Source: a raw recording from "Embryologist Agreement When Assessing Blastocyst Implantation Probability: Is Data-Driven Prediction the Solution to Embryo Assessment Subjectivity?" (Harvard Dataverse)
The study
The authors examine how far embryologists agree when they judge the implantation probability of human IVF embryos from time-lapse video, and compare this with a data-driven model. There are no treatment or control groups. The grade and outcome of this embryo are not given.

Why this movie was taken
It is one recording of many, collected as material for grading and not chosen for any particular event. It shows one living human embryo in a round culture microwell of a time-lapse incubator (EmbryoScope-type, inferred). Grey is label-free transmitted light at one focal plane, with no fluorescent marker; the large ring is the well wall. There are 467 frames, about 15.1 min apart (slightly uneven), from 0.6 to 117.6 h on the instrument's clock; frame 100 = 25.4 h, 200 = 50.4 h, 300 = 75.4 h, 400 = 100.7 h. Clock zero is not stated (inferred: insemination). Insemination method, culture conditions and pixel size are unknown; no stimulus is recorded. Made from compressed video, shrunk to 360 px, corner labels blanked, one fixed linear contrast, no registration. Structures outside the focal plane may be missed; abrupt whole-field changes in position, focus or brightness are probably from the instrument or dish handling.

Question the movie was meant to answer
How does this embryo's appearance change over the recording, and when, as a basis for grading it?

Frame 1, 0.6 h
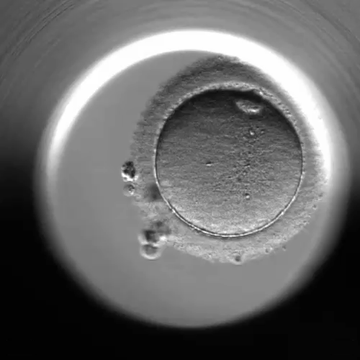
The subject is a single human egg at the start of development, probably newly inseminated. A mature egg waits in metaphase of meiosis II. Sperm entry normally triggers calcium oscillations that release this arrest, so the egg expels a second polar body and forms two pronuclei. Cleavage then divides the stored cytoplasm without growth. The embryonic genome takes over mainly around the four- to eight-cell stage, and the cells later compact and build a fluid-filled blastocyst, usually by day 5. The recording follows how far, and how promptly, this embryo gets along that path, which is what graders judge.

At 0.6 h the egg is still one round cell that nearly fills its zona pellucida, the thick glycoprotein coat, leaving very little perivitelline space. No pronuclei are visible, as expected this early if the clock starts at insemination. The flattened oval body near the egg's margin is probably the first polar body lying over it, though a vacuole cannot be excluded in one focal plane. The cytoplasm is finely granular, with coarser granules and a few refractile inclusions in the interior. A few rounded cells clinging outside the zona are probably leftover cumulus cells; such thorough stripping would suit ICSI, but the method is unknown.

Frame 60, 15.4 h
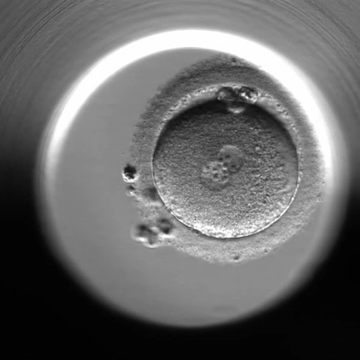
The egg has been fertilised and is now a zygote bringing its two parental genomes together. By about 2.9 h it begins to pull away from the zona beside the oval body, which now sits in the opened perivitelline space, so a polar body fits better than a vacuole. By 3.6 h a cluster of small refractile bodies has joined it, probably the second polar body, already fragmenting as some do in other human zygotes (PMC11989818); meiosis II is then complete.

One pronucleus is faintly visible by about 7.6 h and both by 8.1 h, well apart. They nearly touch by 10.4 h, and by 15.4 h they are larger and pressed together near the centre. The one that began nearer the polar bodies, probably maternal, made most of the early approach. In other studies, dynein draws pronuclei together along microtubules of the sperm aster, while chromatin decondensation and nuclear import swell them as DNA replicates.

Nucleolar precursor bodies already lie on the side of each pronucleus facing its partner by about 9 h, before contact, and they still gather near the shared face at 15.4 h, especially in the probable maternal pronucleus. Granules have also left a clearer cortical rim on one side, probably as organelles shift inward. Both pronuclear envelopes remain intact.

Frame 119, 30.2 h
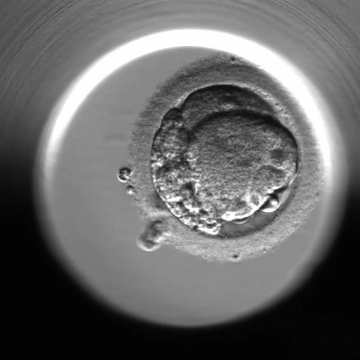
The zygote has entered its first mitosis and divided into two main blastomeres, but at the cost of heavy fragmentation. Its pronuclei stay pressed together until 22.4 h and are gone by 22.7 h. Envelope breakdown would release both chromosome sets to the spindle, which is not resolved here.

At 24.9 h a furrow notches the surface beside the polar bodies, and by 25.2 h it separates two similar-sized cells, so the division is roughly meridional. An actomyosin ring normally cuts such a furrow. Fragmentation starts as the furrow closes: small bodies already sit at the cleft's opposite end, and by 26.4 h they fill that flank. Much of the material seems to come from one blastomere, which rounds up with an irregular, trailing lobe and by 28.4 h looks clearly smaller than its sister. Cortical blebs are probably pinching off, through unstable contractility or faulty cytokinesis. Fragments can remove cytoplasm and sometimes chromosomes, though neither content nor cause is visible.

By 30.2 h the larger blastomere overlaps the smaller, with fragments massed beside them. A further division is not clear, and overlap hides their true sizes. Timing is ordinary, but this much fragmentation would lower most grades.

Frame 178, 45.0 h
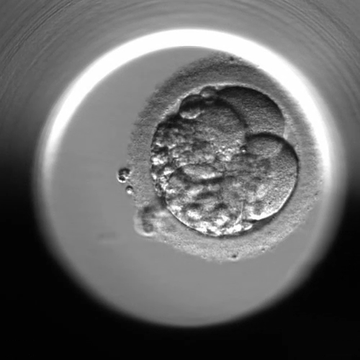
One of the embryo's two blastomeres has cleaved again, but at least part of the cytoplasm is still tied up in fragments. From 32.7 to 35.2 h the front blastomere becomes smooth and round while the other slips almost wholly behind it. Stacking is likelier than fusion, since the visible cell is smaller than the original egg. The rounding fits cortical tension rising before mitosis: the cell elongates at 36.5 h and is cut in two by 36.7 h. No furrow is seen in the rear cell, so three blastomeres are clear. A smooth territory that appears beside the fragments by 37.8 h could be a fourth, from the rear cell, or packed fragments, so synchrony cannot be judged.

A rounded body about a quarter of the egg's diameter bulges beside the front cell by 31.5 h, persists through its division, and fades into the outline of one daughter by about 37.6 h. It is probably a large bleb or fragment taken back in, although it may have left the focal plane. On day 2 in other embryos, fragments under 45 µm almost always lacked DNA (PMC11092204).

The three clear cells then hold their arrangement to 45.0 h, suggesting interphase. The doubtful territory becomes lumpier by 40.0–42.5 h, either because it is fragmenting or because older fragments overlie it. Cleavage machinery still works, but persistent fragmentation would weigh against the grade.

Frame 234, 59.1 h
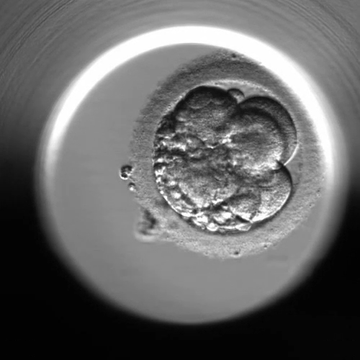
At least two of the embryo's three clear blastomeres have divided, so the third round of cleavage is under way at an ordinary pace. By 47.3 h the front blastomere has rounded into a smooth sphere, probably through cortical stiffening before mitosis. By 49.8 h smaller cells replace the larger ones, with about five distinguishable. The front cell probably gave the small cell beneath the polar bodies and another in the centre, while its neighbour split in two; the rear cell may not have divided.

The fragment-rich flank breaks up into discrete rounded bodies at 47.3 h, weakening the earlier case for an intact fourth blastomere there.

After 49.8 h the new cells broaden and flatten against one another, as cells do when mitotic tension relaxes and adhesion resumes. They then largely hold their arrangement from 54.3 to 59.1 h, probably in interphase. Their distinct outlines argue against compaction. Genome activation usually begins around now but is not visible. Persistent fragments still count against the grade.

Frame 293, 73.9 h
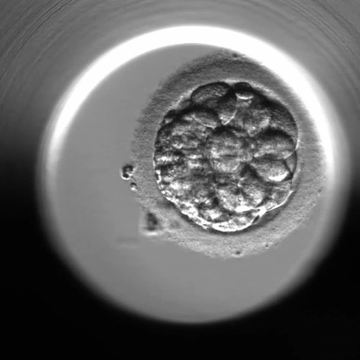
After a long quiet interphase, the embryo goes through a burst of cleavage that takes it past the eight-cell stage on day 3. From 59.1 to 64.1 h its blastomeres barely move, consistent with the longer cycles seen around genome activation in other human embryos. By 64.1 h a small body emerges in the notch between two cells, and by 66.4 h it is a smooth sphere. It is probably a bleb or new fragment, since a polar-body remnant is still visible elsewhere.

The large front blastomere rounds up by 66.4 h, and two similar-sized cells occupy its place by 68.9 h. Other territories subdivide by 71.4 h, so the divisions are staggered rather than synchronous. By 73.9 h at least ten cell-like outlines are visible, although fragments and overlap make the count uncertain.

The smaller cells now spread around the zona's inner face, closing most of the perivitelline space, probably by rearranging and flattening rather than growing. Their scalloped borders argue against full compaction. The fragmented flank is less distinct, but hidden fragments are as likely as resorbed ones.

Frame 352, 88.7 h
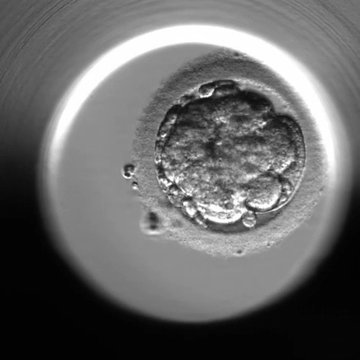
The embryo compacts into a morula and leaves much of its old debris outside. Its blastomeres are still distinct at 76.4 h. From 78.9 to 83.7 h their boundaries fade, starting in the interior, while cells on the side away from the fragments stay scalloped longest. By 86.2 h most cells form one smooth-edged mass. In other studies, actomyosin tension at the outer surface drives human compaction, while E-cadherin holds the contacts together; neither is visible here. The timing is ordinary for day 4.

As the mass draws in, small bodies become distinct in a rim along the fragmented flank, so the fragments noted earlier were at least partly hidden, not resorbed. Fragments probably lack the contractility or adhesion to join.

Compaction is incomplete or locally relaxing: at 88.7 h a rounded cell stands out at the margin, perhaps dividing or excluded. Beside it, a thin granular crescent lines the zona, probably a flattened outer cell. No clear blastocoel is visible yet.

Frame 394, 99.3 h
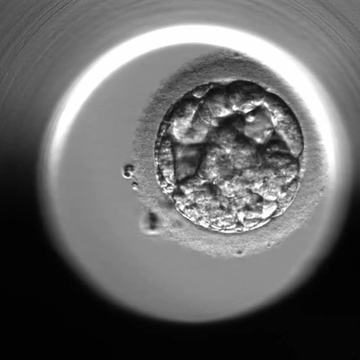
The embryo has begun cavitating, turning from morula to early blastocyst. Compaction tightens first: by 90.5 h the rounded marginal cell has drawn back into the mass, making permanent exclusion less likely. Another cell bulges beside it, then flattens along the zona; by 97.5 h this region looks like part of an outer wall, probably early trophectoderm.

From 94.0 to 95.8 h cell borders reappear and the embryo fills most of the perivitelline space. Small clear gaps open by 97.5 h, and by 99.3 h they are larger, angular pockets between the outer cells and an inner cluster. Their straight-sided shape suits fluid between cells better than rounded vacuoles. In mouse embryos, sealed outer cells pump sodium inward, water follows, and pressure forces contacts apart into small lumens that later merge.

The inner cluster cannot yet be called inner cell mass in one plane. The fragments look less distinct, probably squeezed against the zona. Timing is favourable, despite the early fragmentation.

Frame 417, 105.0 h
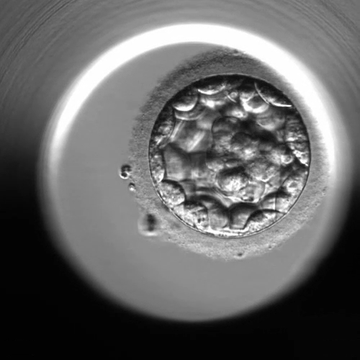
The embryo is inflating into a blastocyst, though not smoothly. At 100.3 h its pockets are still open and angular. By 101.3 h they shrink as cells beside them bulge inward, and at 102.0 h few remain in this plane. Its overall width falls by only 2–3%, so this is not a full collapse. A brief leak through seals opened by dividing cells could explain it, but so could fluid moving out of focus.

Clear spaces begin to reopen by about 102.5 h, narrow again briefly near 103.5 h, and by 105.0 h join around much of a central cluster. The embryo is then 6–7% wider than at 99.3 h, about a fifth more in volume if near-spherical, with most of the gain after 104.0 h, and it presses a thinning zona outward. This indicates that the outer layer now seals well enough to hold pumped fluid under pressure.

Many outer cells still dome into the cavity, so the trophectoderm has yet to flatten. The cluster is probably becoming inner cell mass seen face-on, though its attachment is hidden. The fragments no longer obstruct expansion.

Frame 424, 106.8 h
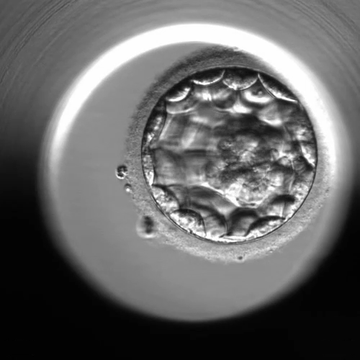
The blastocyst is now inflating steadily, with no repeat of the earlier setback. Between 105.0 and 106.8 h it widens by about 8%, growing in every interval. If it is roughly spherical, that adds about a quarter to its volume. Cleavage alone adds no volume, so this is probably fluid pumped in by the outer cells and held by their junctions. The zona thins further as it stretches.

The trophectoderm is stretching unevenly. Cells on the side opposite the central cluster are already thin, and a clear cavity has widened beside them, while many elsewhere still dome inward.

The cluster changes most. Its separate rounded cells merge by 106.1 h into a granular mass with a smoother edge facing the cavity. This could be inner cell mass compacting through tighter adhesion, but expansion may also have carried its cells out of focus. As the cavity grows, the mass sits increasingly off-centre, supporting an inner cell mass identity without proving it.

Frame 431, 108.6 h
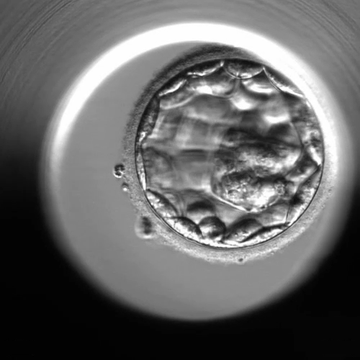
The blastocyst keeps inflating without a setback, widening by another 7–8%, or about a quarter in volume if roughly spherical. The zona thins further as its inner face is pushed outward, and many outer cells now dome less deeply, so pressure is probably stretching the trophectoderm into a thinner epithelium.

One outer cell, on the wall near the cluster's cavity-facing edge, probably divides. Its region changes shape by 108.1 h, a rounded body stands out at 108.3 h, and two rounded bodies lie there by 108.6 h. No chromosomes are resolved, so blebbing remains possible. Expansion continues throughout, so the wall stays sealed during this local rounding.

The cluster's earlier merging was not final: separate rounded cells reappear at 107.1–107.3 h, then blend into a lumpy, two-lobed mass by 108.3–108.6 h. Its cells are probably still rearranging and adhering, though focus may contribute. With the cavity wider opposite it, the mass lies clearly toward one side, strengthening its probable inner cell mass identity.

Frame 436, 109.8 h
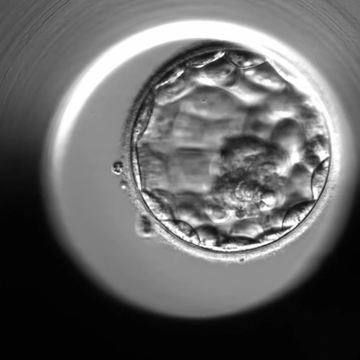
The blastocyst keeps pumping and holding fluid, widening by another 6–7%, about a fifth in volume if roughly spherical, without a pause. The zona, pressed outward, is visibly thinner.

Pressure now seems to be rearranging the contacts between the cluster and the wall. Until 109.1 h an elongated cell spans from the cluster to the outer wall on its nearer side. By 109.3 h it draws back, and by 109.6–109.8 h rounded cells dome from the wall there, with clear gaps beside the cluster. The bridge has probably let go and recoiled as fluid opened the space, though tilting out of focus is possible. The cluster's main anchorage is therefore probably above or below this plane, so its offset position is weaker evidence for inner cell mass than I suggested.

The cluster's two lobes become lumpier, with small rounded bodies along its edge by 109.6 h. These could be loosening cells, blebs or fragments. The pair of rounded wall bodies settles flatter by 109.1 h, fitting a completed division.

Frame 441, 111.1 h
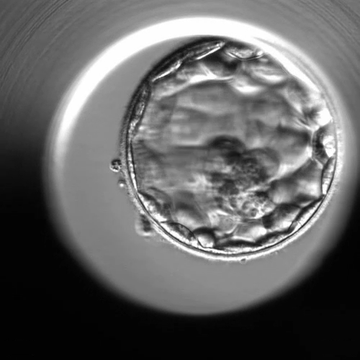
The blastocyst keeps filling, widening by about another 5%, or roughly 15–17% in volume if near-spherical, and its outer layer is now visibly under tension. Beside the cluster, where the probable bridge let go, the cell that domed inward at 109.8 h is no longer distinct by 110.3 h. A broad, angular sheet lies there instead, probably trophectoderm stretched flat as the cavity enlarges, although some cells may have left focus.

One wall cell there rounds up by 110.6 h, then becomes angular by 111.1 h, with taut edges converging on it from its neighbours. It may be mitotic or simply contractile, but no daughter pair is visible. Those edges suggest that junctions carry pull from cell to cell while the wall stays sealed.

The cluster resolves into granular lobes at 110.3 h, then blurs into a smaller-looking, irregular mass. It still lacks a clear attachment to the visible rim, supporting anchorage above or below this plane. Its blurring could mean movement with the expanding wall rather than cell loss.

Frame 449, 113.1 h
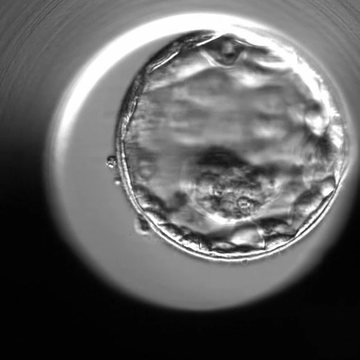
The blastocyst is still inflating, widening by roughly another 4–6%, or about 12–19% in volume if near-spherical, and the strain may now be concentrating at one point. Beside the wall cell where taut edges met, the smooth outline gives way to a local outward bulge, clear only by 113.1 h. The zona may be yielding there, perhaps an early step toward hatching, but contact with the well wall could distort it too, and no cell is clearly outside. That wall cell narrows along the rim from 111.8 h and is indistinct by 113.1 h, so it was probably stretched flat or moved out of focus; still no daughter pair is visible.

The cluster gathers from an irregular mass at 111.3 h into a broad, rounded one by 112.1–112.3 h, then keeps a smooth, sharp lower border. This argues against cell loss and favours a cohesive inner cell mass seen face-on. Small round bodies within it could be vacuoles, fragments or dying cells.

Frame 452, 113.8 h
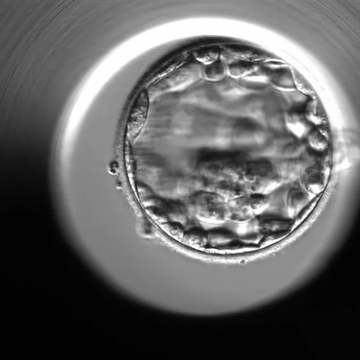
The blastocyst's run of steady inflation ends in a partial collapse. The embryo's width inside the zona falls slightly by 113.3 h and then faster, by about 7% at 113.8 h, or roughly a fifth of its volume if near-spherical. The zona recoils into a thicker coat, so its stretch was largely elastic. Fluid has probably escaped through loosened trophectoderm junctions, possibly with active actomyosin contraction; in mouse embryos, mitotic cells can open such leaks.

As tension drops, the wall cells regain depth. Opposite the earlier outward bulge, a thin cell swells into a lens, while cells elsewhere round and dome inward, so this doming need not mean division.

The bulge has withdrawn, but a refractile patch appears outside the zona there from 113.6 h. Escaped material or a strained zona is possible, as is well-wall optics, so a breach remains unproven.

The cluster loses its smooth border and separates into lobes, suggesting that its earlier smoothness depended partly on tension or focus. The cavity persists.

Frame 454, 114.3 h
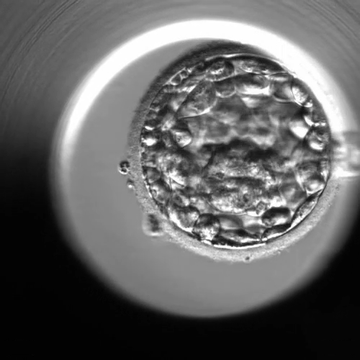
The blastocyst's collapse deepens and slightly quickens. Its width inside the zona falls by about 4% by 114.1 h and another 5% by 114.3 h, roughly a quarter of its volume over the interval if near-spherical. The zona recoils further into a thick coat, and fluid must be escaping faster than the trophectoderm can pump it in.

The slackened trophectoderm buckles and crowds. Opposite the earlier bulge, the lens-shaped cell rounds further by 114.1 h; by 114.3 h small rounded cells line the zona there, with larger ones projecting behind them. This is too fast for proliferation.

Shrinkage is lopsided: the wall by the former bulge barely moves while the opposite side retreats, and the refractile patch outside enlarges. Extruded material holding the embryo at a zona breach could explain both, although contact with the well remains possible.

The cluster's smooth lower border returns despite falling tension, so I was probably wrong to attribute it partly to tension; focus or the cells' own cohesion fits better.

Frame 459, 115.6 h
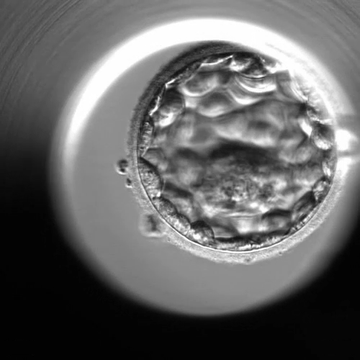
The blastocyst stops collapsing and begins to refill, so the trophectoderm has resealed and its pumping again outpaces leakage. Its width inside the zona falls another 2–3% to a minimum near 114.8 h. It then regains about 8% by 115.6 h, roughly a quarter in volume if near-spherical, though still short of its peak. Such prompt recovery suggests a temporary junctional leak rather than lasting damage.

The wall on the side that retreated moves back outward. By 115.1 h the small rounded cells crowded there give way to longer, lens-shaped cells lying along the zona, which supports buckling rather than proliferation. Cells elsewhere still dome inward, so tension is only partly restored.

The cluster is compact, with a smooth lower border, at 114.6–114.8 h. It then becomes more granular and blurred, probably as reinflation shifts it from focus, though loosening is possible.

The refractile patch contracts to a compact bright spot by 114.6 h and persists during refilling. With no cell clearly outside, this weakens my idea of extruded material tethering the embryo and makes well-wall optics more plausible.

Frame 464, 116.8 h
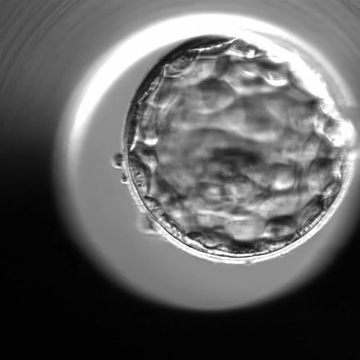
The blastocyst refills steadily and has nearly regained its pre-collapse size, so the trophectoderm's seal is holding under renewed pressure. Its width inside the zona grows by another 10% or so, about a third in volume if near-spherical, and the zona is stretched thin again. A wall cell domed inward opposite the cluster is drawn out flat by 116.3 h, and lens-shaped cells elsewhere also thin.

Near that wall, one broad cell gives way to several bright bodies at 116.1 h, then two rounded cells side by side from 116.3 h. This probably marks a division, although no chromosomes are resolved and focus may contribute.

The outward bulge returns at its earlier site by 116.6–116.8 h, with a rounded body reaching the enlarged bright patch. Its return with pressure revives local zona yielding, perhaps early herniation, so I may have leaned too far toward well-wall optics; contact with the well still prevents a firm call.

The cluster grows more blurred, probably by moving out of focus as the wall expands.

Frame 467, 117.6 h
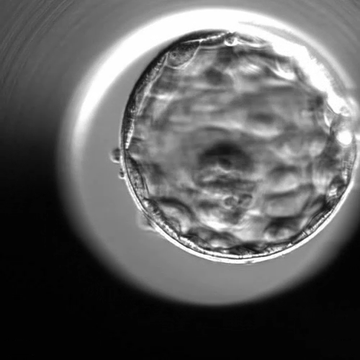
The blastocyst ends the recording still inflating, with its collapse fully reversed. Its width inside the zona grows by another 3–4%, roughly a tenth in volume if near-spherical, and the zona stays thin. The trophectoderm therefore still pumps and seals. Opposite the former bulge, a cell that domed inward at 116.8 h is flat by 117.1 h and the wall there becomes a longer, thinner sheet. Other cells remain thick or domed, so stretching is uneven.

At the bulge, the rounded body is gone by 117.1 h. A compact bright spot now lies within a smoother rim, beside a curved, lens-shaped cell. Because the bulge eases while the embryo grows, early herniation looks less likely than I suggested. A small refractile bump outside persists, so yielding or well contact stays unresolved; no hatching is visible.

The cluster's granular texture sharpens by 117.3 h, and small round bodies stand out at 117.6 h, probably vacuoles, fragments or dying cells. Inner cell mass quality remains uncertain in this plane, but reaching an expanded blastocyst by day 5 outweighs much of the early concern about fragmentation.

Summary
This human egg became an expanded blastocyst by cleaving its stored cytoplasm, then sealing and inflating itself. One round cell at 0.6 h, it had two pronuclei by 8.1 h, which met near the centre and were gone by 22.7 h. The first cleavage (24.9–25.2 h) gave two similar blastomeres, but fragments began to form as the furrow closed and were heavy by 26.4 h. Later divisions followed near 36.6 h and 49 h, then a quiet interphase, with at least ten cell-like outlines by 73.9 h. Compaction (78.9–86.2 h) drew most cells into one mass and left small fragments at its rim. Fluid pockets opened by 97.5 h, shrank briefly near 102 h, then merged around an inner cluster. Probably through ion pumping and tight junctions, as known in mouse, the outer cells inflated the cavity, stretching themselves and the zona. A partial collapse began near 113.3 h and bottomed at 114.8 h, after a loss of roughly 45% of volume if the embryo is near-spherical. Refilling nearly restored the earlier size by 116.8 h, and inflation continued to 117.6 h.

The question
The movie answers the question clearly for the sequence and approximate timing of change, but only partly as a basis for grading. Cleavage, compaction and cavitation were ordinary to favourable in pace if the clock starts at insemination. The main early fault, fragmentation, arose in little more than an hour at first cleavage and is plain at 30.2 h; 73.9 h shows many-celled cleavage, 86.2 h compaction, 106.8 h a cavity, 113.8 h collapse and 117.6 h recovery. The collapse falls a little short of the 50% volume loss that one clinical study used to define blastocyst collapse (PMC6993169). Only one blastomere is clearly seen to divide near 36.6 h, so early cell counts and synchrony stay uncertain, as do inner cell mass quality and its attachment in one plane. With no grade or outcome given, the movie cannot show whether these features predicted implantation.

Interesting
1. Fragments reappeared outside the compacting mass, yet a blastocyst formed. Compaction may exclude cytoplasm lacking adhesion or contractility. I am fairly confident of the exclusion, not of the cause or fragment contents. Membrane and DNA labels with E-cadherin staining, in donated embryos, would test this.

2. A local outward bulge preceded the collapse, and shrinkage was greater on the opposite side. A weak zona site or nearby leak could link them, but well contact could also explain the asymmetry. The collapse is clear; the link is speculative. Focal stacks with a dye in the medium or cavity could locate a leak, and shallower or wider wells would test contact.

3. The zona thinned to about a quarter of its earlier thickness at peak inflation, about half what stretching at constant volume would give, then recovered during the collapse to at least its thickness at the same embryo size before. I am confident of the reversibility, which suggests a largely elastic coat and argues against lasting loss of material. The extra thinning may be water squeezed out, or an optical effect at the indistinct outer edge. Three-dimensional thickness measurements and micropipette aspiration would test both.

